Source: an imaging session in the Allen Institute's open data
# A motor cortex neuron that waited for the spout it controlled

For 42 minutes, one neuron in a mouse's motor cortex was wired to a water spout. The brighter its calcium signal, the faster the spout slid towards the mouth. The spout arrived on 205 of 220 trials, and over the first 36 minutes the neuron doubled its rate of bursting. This looks like a cell learning to command a machine.

Much of the influence seems to have run the other way. The spout crept forward on the neuron's resting glow alone, and the neuron tended to burst once the spout was already close. Its timing was worse for the task than chance. It behaved as one member of a circuit whose cells take turns as the spout approaches, the mouse drinks and the licking ends. Only after nearly half an hour did it begin to answer the tone that started each trial.

## The circuit and the task

Layer 2/3 of motor cortex receives input from sensory cortex and thalamus, and excites the deeper neurons that project to the brainstem and spinal cord. Connecting one of its cells to a reward asks how precisely the brain can find and strengthen a useful neuron. In the published version of this task, mice raised the activity of that "conditioned neuron" within tens of trials, while most surrounding cells changed little (Daie and colleagues, bioRxiv, 2026).

Here a three-month-old, water-restricted male was imaged 150 µm deep in primary motor cortex, at 58 frames per second. The experimenter picked 23 cells: the conditioned neuron and 22 others in the same field, which I call its neighbours. The mouse carried the gene-editing enzyme Cas9, but the records name no edit, calcium indicator or cell type, and do not say how much training came before.

The cells were first recorded for under two minutes with no task. Then each trial began with a tone, and the neuron had 10 s to bring the spout 7 mm forward. A lick within 2 s of arrival released water. After a pause of 3 s, the neuron had to stay quiet for 0.2 s before the spout withdrew, and the next tone followed within a second. The experimenter cut the gain between neuron and spout three times, by a third in all.

All measurements below come from this one session. Activity is given as a percentage of a cell's resting fluorescence. "Early" means the first 48 trials and "late" means trials 145 to 191, after which the mouse began to ignore the spout. Error bars and bands in the figures are standard errors.

## The neuron's resting glow did most of the work

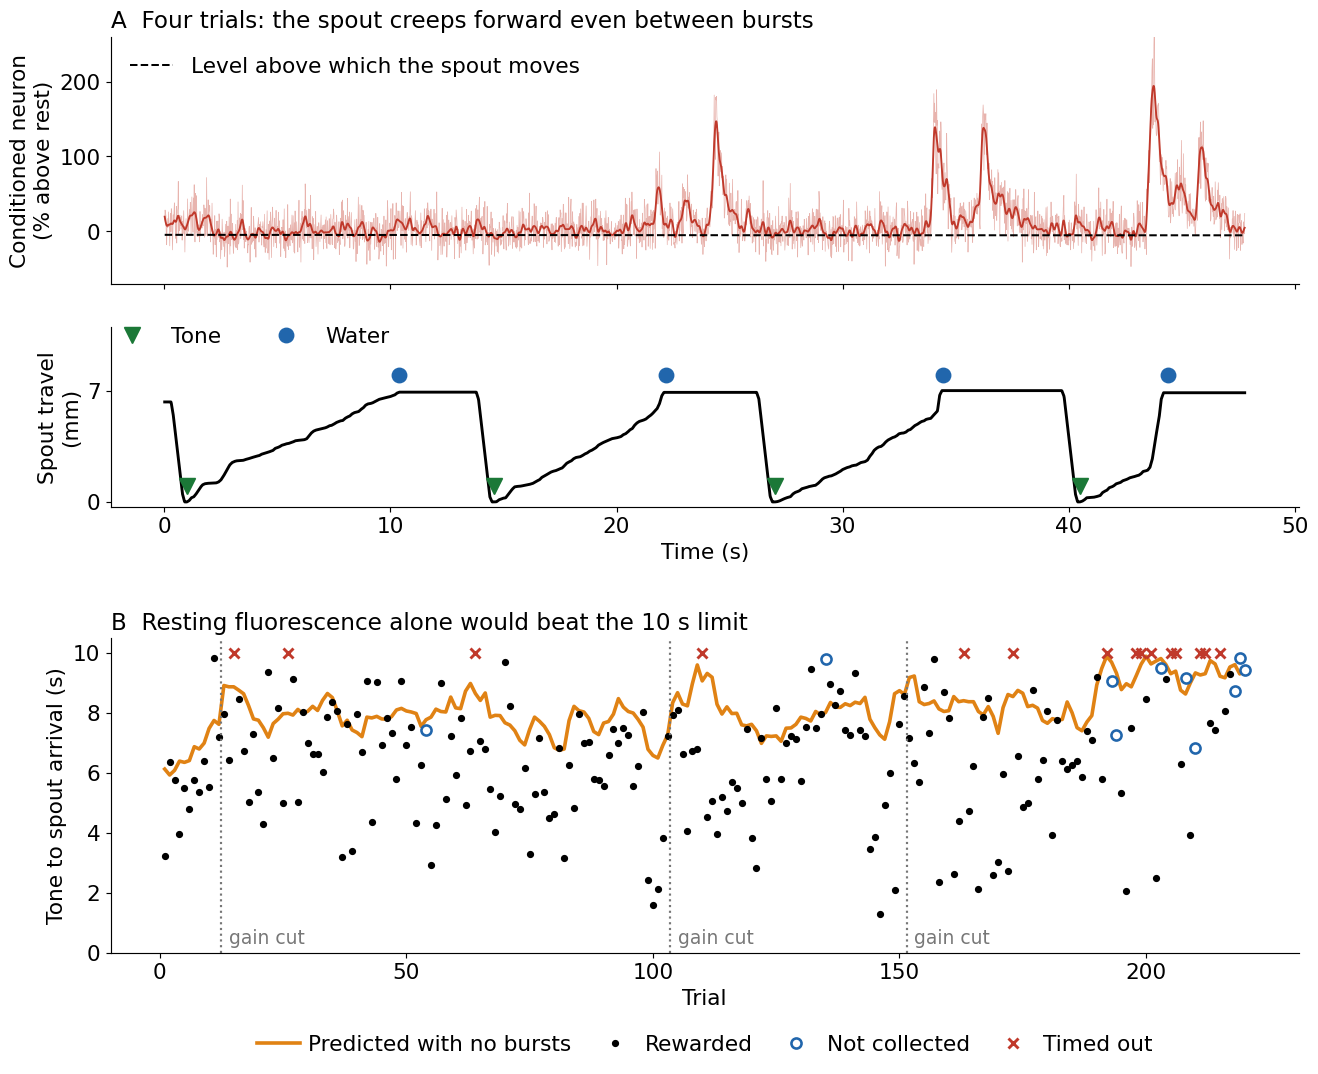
The conditioned neuron was quiet most of the time. It produced 348 bursts, counted as brief rises to more than 50% above rest, each probably a cluster of spikes. A typical burst doubled its fluorescence, lasted 0.4 s at half height, and was worth about 3 mm of spout travel.

Yet the spout also moved between bursts. The level above which it advanced lay about 8% below the cell's average between-burst fluorescence, so two-thirds of quiet frames pushed it forward. Quiet periods supplied about 60% of all travel. Fed only this resting signal, a simulated spout arrives in about 8 s and beats the deadline on 98% of trials.

That estimate is somewhat generous, because the real spout arrived on 57 of the 72 trials without a burst, or 79%. Bursts did help. No trial with a burst timed out, and the median arrival took 5.9 s with a burst against 7.8 s without.

The cause lies in the interface, which added up resting light and measurement noise as if they were activity. The consequence is biological. The mouse faced a world in which water usually came by itself and a burst saved about two seconds. The high success rate says little about control, and the pressure to learn was probably weak.

## The conditioned neuron burst when the spout came near

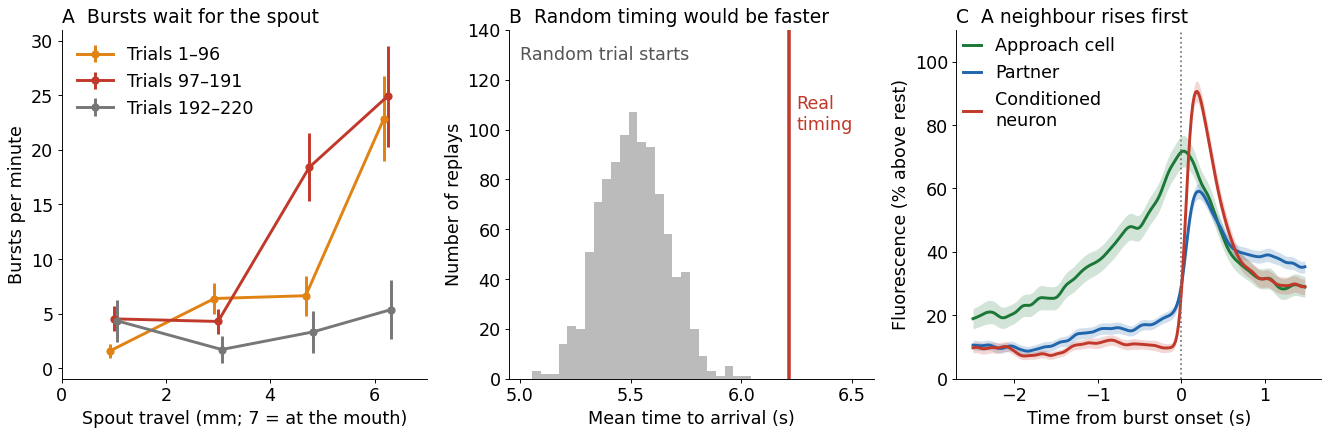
The best strategy would be to burst straight after the tone. The neuron mostly did the opposite. While the mouse was engaged, it burst 4 times a minute over the first 4 mm of travel and 17 times a minute over the last 3 mm. This was not just one burst pulling the spout close for the next, since the first burst of each trial showed the same contrast, 4 against 18 a minute. Nor did the bursts follow tongue contact: 91% of those made during the approach came before the trial's first lick.

Waiting had a cost. Replayed through the interface with the true trial starts, the neuron's activity delivers the spout in 6.2 s on average. With trials starting at random moments in the same activity, it takes 5.5 s, and all 1,000 random replays were faster than the real timing. The rule that trials begin from quiet explains only a little of this, since shuffled activity obeying all the task's rules takes 5.7 s.

Was the circuit following the spout, or counting time from the tone? The creep helps to separate the two, because it carried the spout different distances in the same time on different trials. Spout position predicted the first burst better than elapsed time did. From a second after the tone until the first burst or lick, position also beat time in all 22 neighbours, judged on held-out trials. The advantage was reliable in 13 of them, and in 9 after allowing for shared brightening that could itself have sped the spout. The signal was modest. Position explained about 4% of the variance in the median cell against under 2% for time, and about 20% in the best two cells.

One neighbour, which I call the approach cell, climbed for more than a second before the bursts made during the approach and peaked as they began. It showed no such climb before bursts between trials. Another, the partner, rose together with the conditioned neuron in both settings.

The probable mechanism is a loop through the animal. The mouse senses the spout nearing, perhaps with its whiskers, and prepares to drink. That preparation recruits the conditioned neuron, whose burst pulls the spout the rest of the way. The order of events supports this reading, but it does not show that the approach cell excites the conditioned neuron.

## Drinking unfolds as a sequence of bursts and pauses

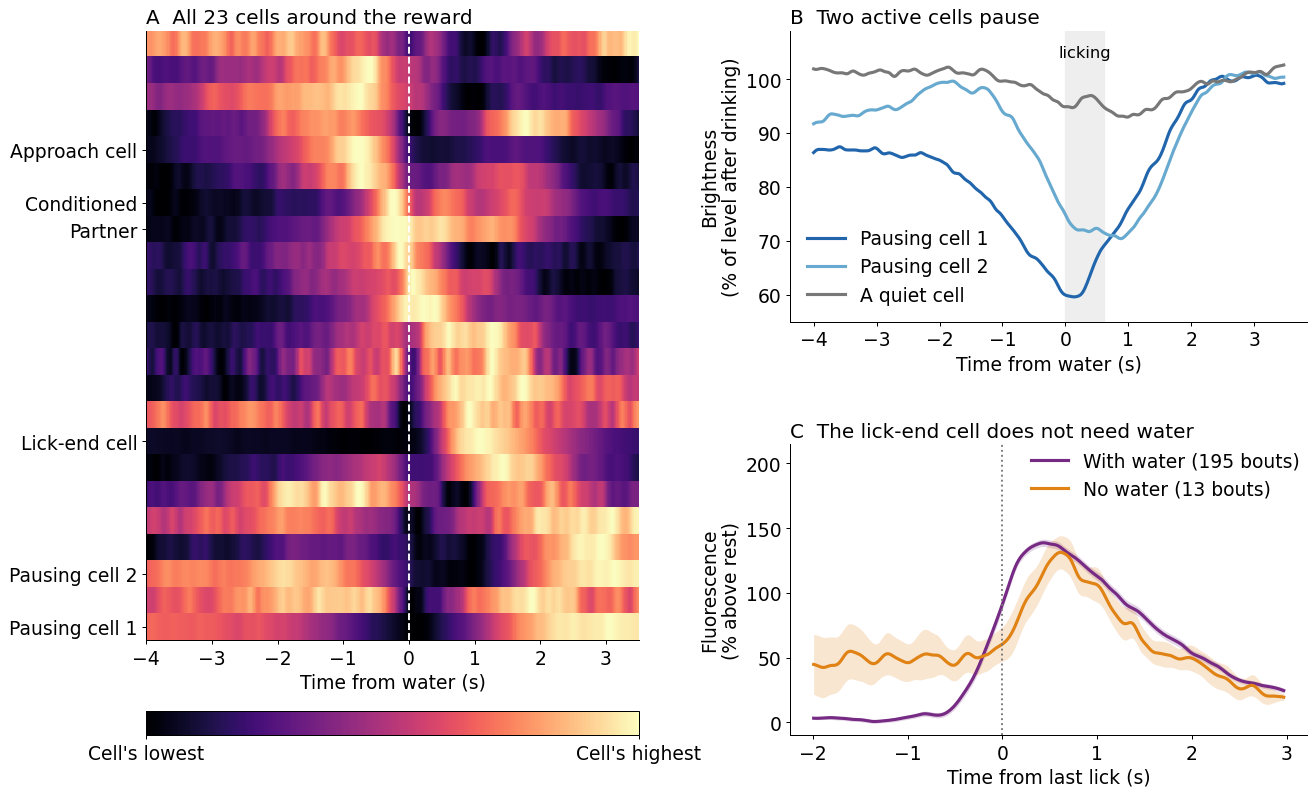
Every one of the 23 cells changed around the reward more than it did around random times, although the faintest changes are small enough to be tissue movement. In the figure, the cells are ordered using half of the trials and displayed using the other half.

Four cells, including the approach cell, peaked 0.65 to 0.8 s before the water. The conditioned neuron and its partner peaked about a quarter of a second before it, a timing the interface partly enforces. Two more cells peaked as drinking began. The licking itself was brief, ending a median of 0.6 s after the water, and another set of cells peaked in the following seconds.

The groups that made up this sequence existed before the day's first trial. Three of the early-peaking cells were already correlated at 0.81 to 0.88 without the task, and the conditioned neuron and its partner at 0.71. Across all 253 pairs, the pattern of correlations without the task matched that in the task at 0.76. The task therefore seems to have called up existing groups, held together by shared input or local connections.

**Two cells signalled by pausing.** They were active for much of the trial and dimmed around drinking. Relative to their level afterwards, they lost 39% and 28% of their brightness, and each dipped on at least 97% of engaged, rewarded trials. The first was halfway down 0.9 s before the water and halfway back 1.2 s after it. The second followed about half a second later at both ends. The first cell was unusual in dwelling at two levels, high and low, where most of its neighbours made brief excursions from rest.

Dimming during licking is just what brain movement can fake, and the tissue did shift by about 4 µm. However, the three quietest cells lost 8% or less over the same period. The first cell's pause was equally deep when the shift was small, and this cell also entered its low state when the tissue was still. The second cell's pause shrank by about a third when the shift was small, so part of it may be an artefact.

Sustained activity with sharp pauses could belong to inhibitory interneurons, whose silence would release the cells active at drinking. It could equally belong to excitatory cells that support a waiting posture. Both are guesses.

**The largest response came as licking wound down.** One cell, the lick-end cell, looked like a reward detector. It rose above twice its resting fluorescence after 182 of 195 rewards, reached half height 0.5 s after the water, and stayed up for about 1.6 s. During anticipatory licking before the water it was almost silent.

But it did not need water. The mouse made 13 bouts of at least three licks that earned nothing, and the cell responded to 12. Its median peak after the last lick was 159% above rest for dry bouts and 167% for rewarded ones. Five of the dry bouts came on timed-out trials, when no water had been given at all, and the cell responded to all five.

The link to the last lick was loose. Four in five responses to reward began before it, and they kept time more closely with the water. Longer drinks delayed the response only slightly, with a correlation of 0.2 to 0.3, and the cell was sometimes active in the middle of dry bouts. It may accompany an action that tends to close a bout, such as shutting the jaw or swallowing. Cerebellar Purkinje cells are known to ramp before lick bouts end (Gaffield and colleagues, eLife, 2022), and the cerebellum reaches motor cortex through the thalamus. Whether that route drives this cell is unknown.

## Bursting doubled, and the neuron began to answer the tone

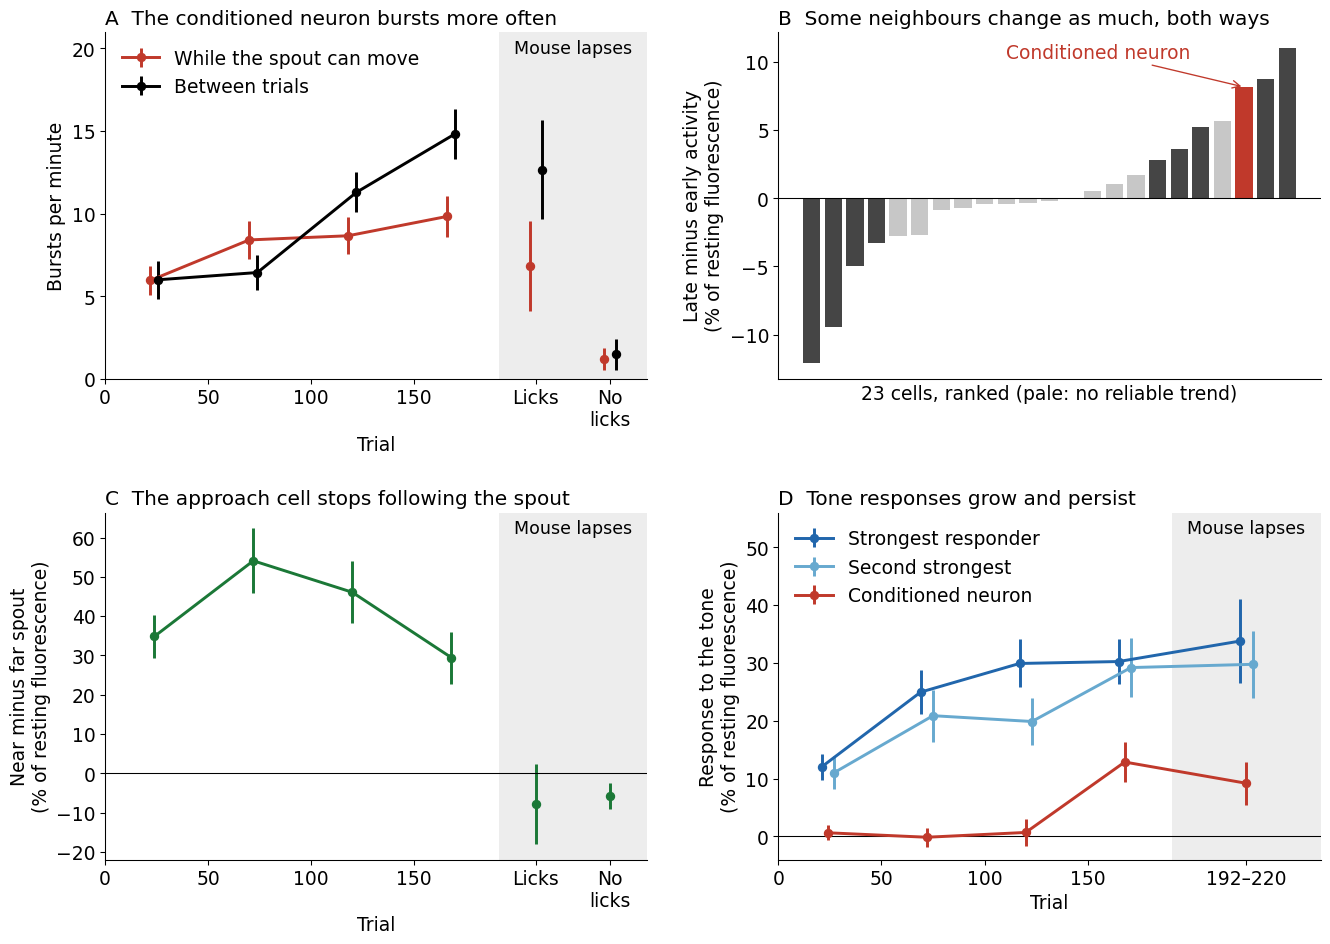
The conditioned neuron burst 5.8 times a minute early in the session, the same as before the task, and 12.1 times a minute late. Its median burst grew only from 85% to 100% above rest, so the main change was in frequency.

Some of this was useful. The rate while the spout could move rose from about 6 to 10 a minute, and the share of travel made during the cell's active moments rose from 28% to 52%. Bursts also began when the spout was a little farther out. Median arrival time held, at 6.7 s early and 6.3 s late, despite the gain cuts. A 3.5% brightening of the cell's resting signal helped here too, by keeping the creep near its original speed.

The larger increase came between trials, from about 6 to nearly 15 bursts a minute. Over the whole session, 166 of the 348 bursts fell in these intervals, which filled 43% of the time. Much of the excess is overspill. The neuron came to burst in longer runs, of 2.1 bursts on average against 1.4 early, and the first burst of a run often finished the trial. Shuffling the late runs in time gives much the same split.

The neuron largely kept its habit of waiting: with the spout far away, its rate rose only from 3 to 5 a minute, against 11 to 23 with the spout near. Gain cuts drew no consistent answer. Each was followed by trials 1.1 to 1.4 s slower, partly because the cuts tended to follow fast trials, and only the first by more bursts.

One thing was new. For 144 trials the neuron all but ignored the tone. In the late trials it brightened by 13% on average, starting about a tenth of a second after the tone. It burst within half a second of the tone on 7 of those 47 trials, against 1 of the previous 144, and five of the seven brought the spout in under 3 s. This is the timing the task favours, but tone responses also grew in the partner and other cells, so it need not have been learned by this neuron in particular.

The conditioned neuron's overall increase was among the three largest of the 23 cells, but it had company. Five neighbours, including the partner, also rose reliably, and four fell. The neighbours' resting glow brightened by a median of 7%, but their average activity above it barely moved, from 13.3% to 13.6%. This argues against a uniform rise in excitability. A cell's correlation with the conditioned neuron before the task did not predict which way it would go.

The high rank agrees with the published finding that the conditioned neuron gains more than most cells. The many changing neighbours fit less well, though these were hand-picked and may be unusually active. One explanation is that reward strengthened the inputs active just before it, and that those inputs also fire just after it. The neuron would then do more of what it already did, at the same moments. Another is that the mouse's movements changed as it drank its fill: licks per rewarded trial fell from 9.1 to 5.2. Uninstructed movements are known to shape activity across the brain (Wang and colleagues, Nature Neuroscience, 2025). With no control session, reinforcement and changing behaviour cannot be told apart.

## When the mouse lapsed, the tone still got through

After 36 minutes and 183 rewards, the mouse began to ignore the spout. It did not lick at all on 16 of the last 29 trials. The spout kept creeping forward, though more slowly, and fell short on nine. A similar stimulus was now presented to a less interested animal.

The circuit largely stopped following it. The approach cell had been brighter with the spout near than far, by 41% of its resting level on average. That preference was already waning, and it now vanished, even on the trials in which the mouse still licked. The conditioned neuron's rate with the spout near fell from 23 to 4 bursts a minute, and its overall rate dropped to 4.5.

That average hides two states. On the 16 trials without a lick, the neuron burst only 1.3 times a minute. On the 13 with licks it burst about 9 times a minute, mostly after the spout had stopped, and its mean activity matched the late trials. Its raised activity was still there whenever the mouse went for the water.

The tone fared differently from the spout. Over the session it excited 12 of the 23 cells, and four clear responders reached half their peak within 50 to 120 ms. The two strongest responses grew from about 11% early to 30% late, while two other cells' responses shrank. During the lapse, the strongest two stayed at 34% and 30%, and both persisted on trials without a lick. The focal plane drifted by roughly 3 µm in these last minutes, but the surviving tone responses and the undiminished peaks of the lick-end cell argue against a failing image.

This patch of cortex thus appears to receive two kinds of drive. A fast, tone-locked input, perhaps an alerting or startle signal, arrives whether or not the mouse goes on to lick. The slower response to the approaching spout depends on engagement, so it probably reflects preparation or active sensing more than passive detection. Satiety is the likeliest reason for the lapse, though fatigue and the lower gain may have contributed.

## What the session suggests

The conditioned neuron drew mainly on the second kind of drive, and picked up a little of the first late in the session. It became more active, but it largely stayed in its place in the drinking sequence, and it fell almost silent on trials the mouse ignored. If any synapses were strengthened, they needed an engaged animal to show their effect.

This is one mouse and 23 chosen cells, with no measure of jaw, whisker or paw movement, and each signal includes some light from surrounding tissue. The reading does make a testable prediction. If the spout stood still until the neuron fired, the approach would no longer be there to prompt the first burst. Trials should then stall more often, unless the circuit strengthened the route from the tone that had just begun to show here.

